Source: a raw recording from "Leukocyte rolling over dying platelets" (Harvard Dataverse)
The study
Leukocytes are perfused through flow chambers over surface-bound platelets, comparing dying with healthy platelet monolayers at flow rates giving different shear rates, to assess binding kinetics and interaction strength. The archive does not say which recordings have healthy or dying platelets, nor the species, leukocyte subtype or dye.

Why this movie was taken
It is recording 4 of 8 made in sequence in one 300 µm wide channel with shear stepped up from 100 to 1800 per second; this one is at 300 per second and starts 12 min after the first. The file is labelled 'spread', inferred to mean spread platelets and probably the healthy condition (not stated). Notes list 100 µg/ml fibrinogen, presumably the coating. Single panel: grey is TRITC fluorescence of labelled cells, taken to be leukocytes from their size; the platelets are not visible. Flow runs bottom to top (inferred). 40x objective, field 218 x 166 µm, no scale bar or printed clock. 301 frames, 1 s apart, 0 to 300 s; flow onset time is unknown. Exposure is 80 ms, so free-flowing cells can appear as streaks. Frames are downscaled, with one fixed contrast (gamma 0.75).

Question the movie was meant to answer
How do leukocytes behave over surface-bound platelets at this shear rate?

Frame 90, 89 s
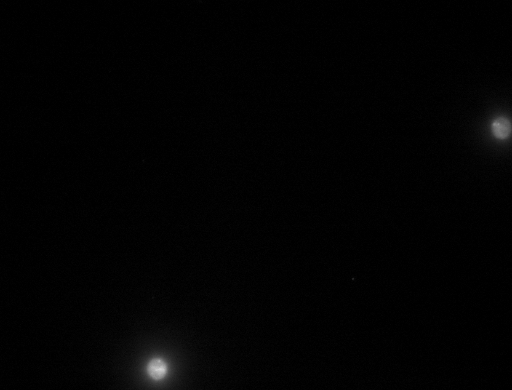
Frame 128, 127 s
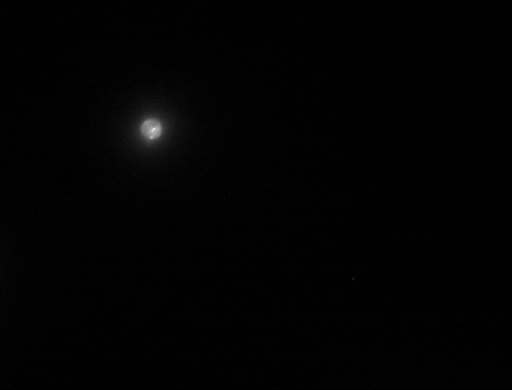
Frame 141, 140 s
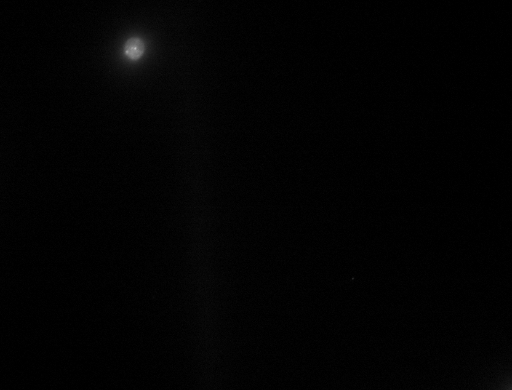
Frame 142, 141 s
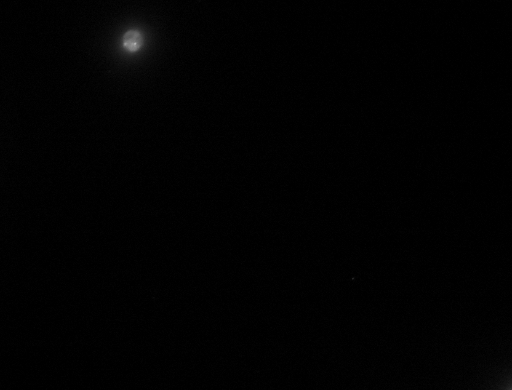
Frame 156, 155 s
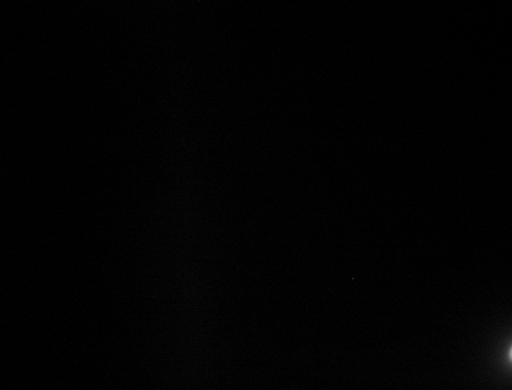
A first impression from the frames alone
Three successive leukocytes slip and brake at the same places along one lane. The notes treat each cell's slips as independent in time, but compared by place they line up. Rough positions from the contact sheets, as distance from the downstream edge: the first cell creeps at about 1 µm/s from 73 to 65 µm (77-85 s), the second slows to about 1.2 µm/s from 76 to 68 µm (198-205 s), and the third falls to 0.4-0.5 µm/s from 69 to 61 µm (248-265 s). Each was faster just before, and all three lie within about 1-2 µm sideways. Upstream, jumps already noted at 57 s, 164 s and 210-211 s interpolate to roughly 145-127 µm from that edge in all three cells. A second speed-up at 65, 185-192 and 227 s falls near 110-90 µm. This suggests fixed landmarks under the lane: ligand-poor gaps where tethers fail and a ligand-rich platelet patch that brakes every passer. The staggered timing would then partly reflect different arrival times over the same ground. Caveats: only three cells, several positions are interpolated, and the second and third cells were clipped during their first slips. The two slip sites are also about one cell circumference apart, so a bald patch on a turning cell is an alternative, although it should not fall in the same place for different cells.

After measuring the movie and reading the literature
Rolling white cells obey a fixed speed map
In one flow channel, cells taken to be white blood cells that roll along the same narrow track tend to speed up and slow down at the same places, and in one field this pattern was still there minutes later at higher flow, so part of their jerky motion is set by the ground under them; what in the ground does it was not seen.

First the limits: the platelets were never imaged here, so the cause on the floor is untested; all recordings come from one channel; and the main movie could not be registered to the later field, so its own landmarks were not re-found.

Rolling is jerky, and the jerks are often modelled as random bond events (PMC1839892) or traced to adhesive patches on the turning cell (PMC5349612). The first reader noticed three cells in one lane slipping and braking at the same places. Three of three do: each jumps near 138 µm from the downstream edge (4-12 µm/s), speeds up near 106 µm (3-5 µm/s) and creeps near 66 µm (0.6-1.2 µm/s). Their profiles correlate at 0.66-0.77 by place, joint p = 0.0004, but -0.13, -0.29 and 0.36 by time since entry. The frame edge cuts two cells during the first slip; measuring all three on the same columns leaves 0.69-0.80. Concurrent cells share no flow pulse.

This movie alone is thin: only one other same-lane pair exists and it does not beat shifted alignments, and some distant lanes also correlate. The later recordings carry the claim. Same-lane pairs passing over 25 s apart correlate positively in 12 of 17, 113 of 140 and 332 of 412 cases, mean about 0.3, well above shift nulls. In the two crowded movies agreement fades within about 10 µm sideways; the sparse one shows no clean decay. A map made at 1800 per second predicts 84 of 88 cells recorded earlier at 600 (mean r 0.51) and 16 of 20 at 300 (0.24); moved 15 µm sideways it predicts nothing. An immobile cell indicates that these three recordings share a field.

Averaging, smoothing and detrending were the same for the displaced and shifted controls, which give zero, so processing did not create the agreement. Something fixed on the floor sets part of the speed. A patch on the cell cannot make a pattern shared by cells and recordings, but much variation is unshared and could be cell-borne or random. Patchy platelet ligand is the natural inference; relief, clumps or material left by earlier cells remain possible.

Ligand layout is known to steer rolling on printed patterns (PMC3110418). What is left as new is reading the map from successive cells on an unpatterned layer and its carry-over across shear. An apparent 2-3 µm downstream shift at each shear step might reflect stretched tethers, but creep is not excluded. In practice, cells in one lane are not independent samples. Next: overlay labelled platelets and P-selectin, and step shear up and back down.

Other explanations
1. Patch on each turning cell: predicts cell-specific phase, not a pattern shared by cells and recordings; no autocorrelation peak near 30 µm, though translation tracking can wash that out (PMC5349612). <3% for the shared part; it may contribute to the unshared part. Cell rotation was not tracked.
2. Common flow pulse: clock-time correlation of concurrent cells averages -0.14 over 14 pairs; pairs >25 s apart agree. <2%.
3. Tracking, clipping, smoothing or frame-rate artefact: same-column test, 12 µm margins, displaced maps near zero, thinning frames does not shift the map. <3%.
4. Chance in three cells: joint p 0.0004, plus later movies.
5. Relief or local flow disturbance by unlabelled clumps or debris: equally fixed; not excluded. About 22%.
6. Material left by earlier cells: not excluded; absence of a trend with elapsed time does not test it. About 8%.
Tests of 5 and 6 (labelled platelets/ligand, surface relief, first cell over fresh ground) cannot be run here.

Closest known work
Nearest opened: PMC5349612 (passages): HL-60 cells on uniformly coated P-selectin; part of the speed variation comes from adhesive patches on the cell that repeat each rotation. Same: stop-go speed has a systematic source. Differs: source on the cell; here on the ground. 
PMC3110418 (passages): HL-60 on printed P-selectin lines follow edges, with edge and band speeds measured. Same: ligand layout steers rolling. Differs: engineered pattern. 
PMC1839892 (passages): jerky rolling modelled as stochastic bond events; no fixed map. 
PMC5663538 (passages): speed versus selectin density and shear as averages; no place analysis. 
PMC10443630 (passages): neutrophil crawling and fidelity on platelet thrombi; not place-locked rolling speed. 
What is left as new: successive cells over an unpatterned layer used to map and cross-predict local rolling speed, and its carry-over from 300 to 1800 per s. From memory only, unchecked: 1990s work on venules and endothelium considered position-dependent rolling speed, so the general idea is probably old.

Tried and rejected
Registering the main movie to movies 5-7: offsets not unique (r 0.33-0.48 at scattered shifts), r about 0 at zero shift; positive control, movie 5 at (0,-4 µm), r 0.47. Rotation period near 30 µm: no peak. Loss of similarity with time: none. Frame-rate cause of the downstream shift: -0.2 and -0.35 µm, intervals including 0; cell-speed cause: +0.9 and -0.2 µm, intervals including 0. DIC movie: not available. Corrected on re-check: my earlier description of the lower stretch as unclipped was too loose; the discs touch the edge there but are not cut by more than about 2 pixels.

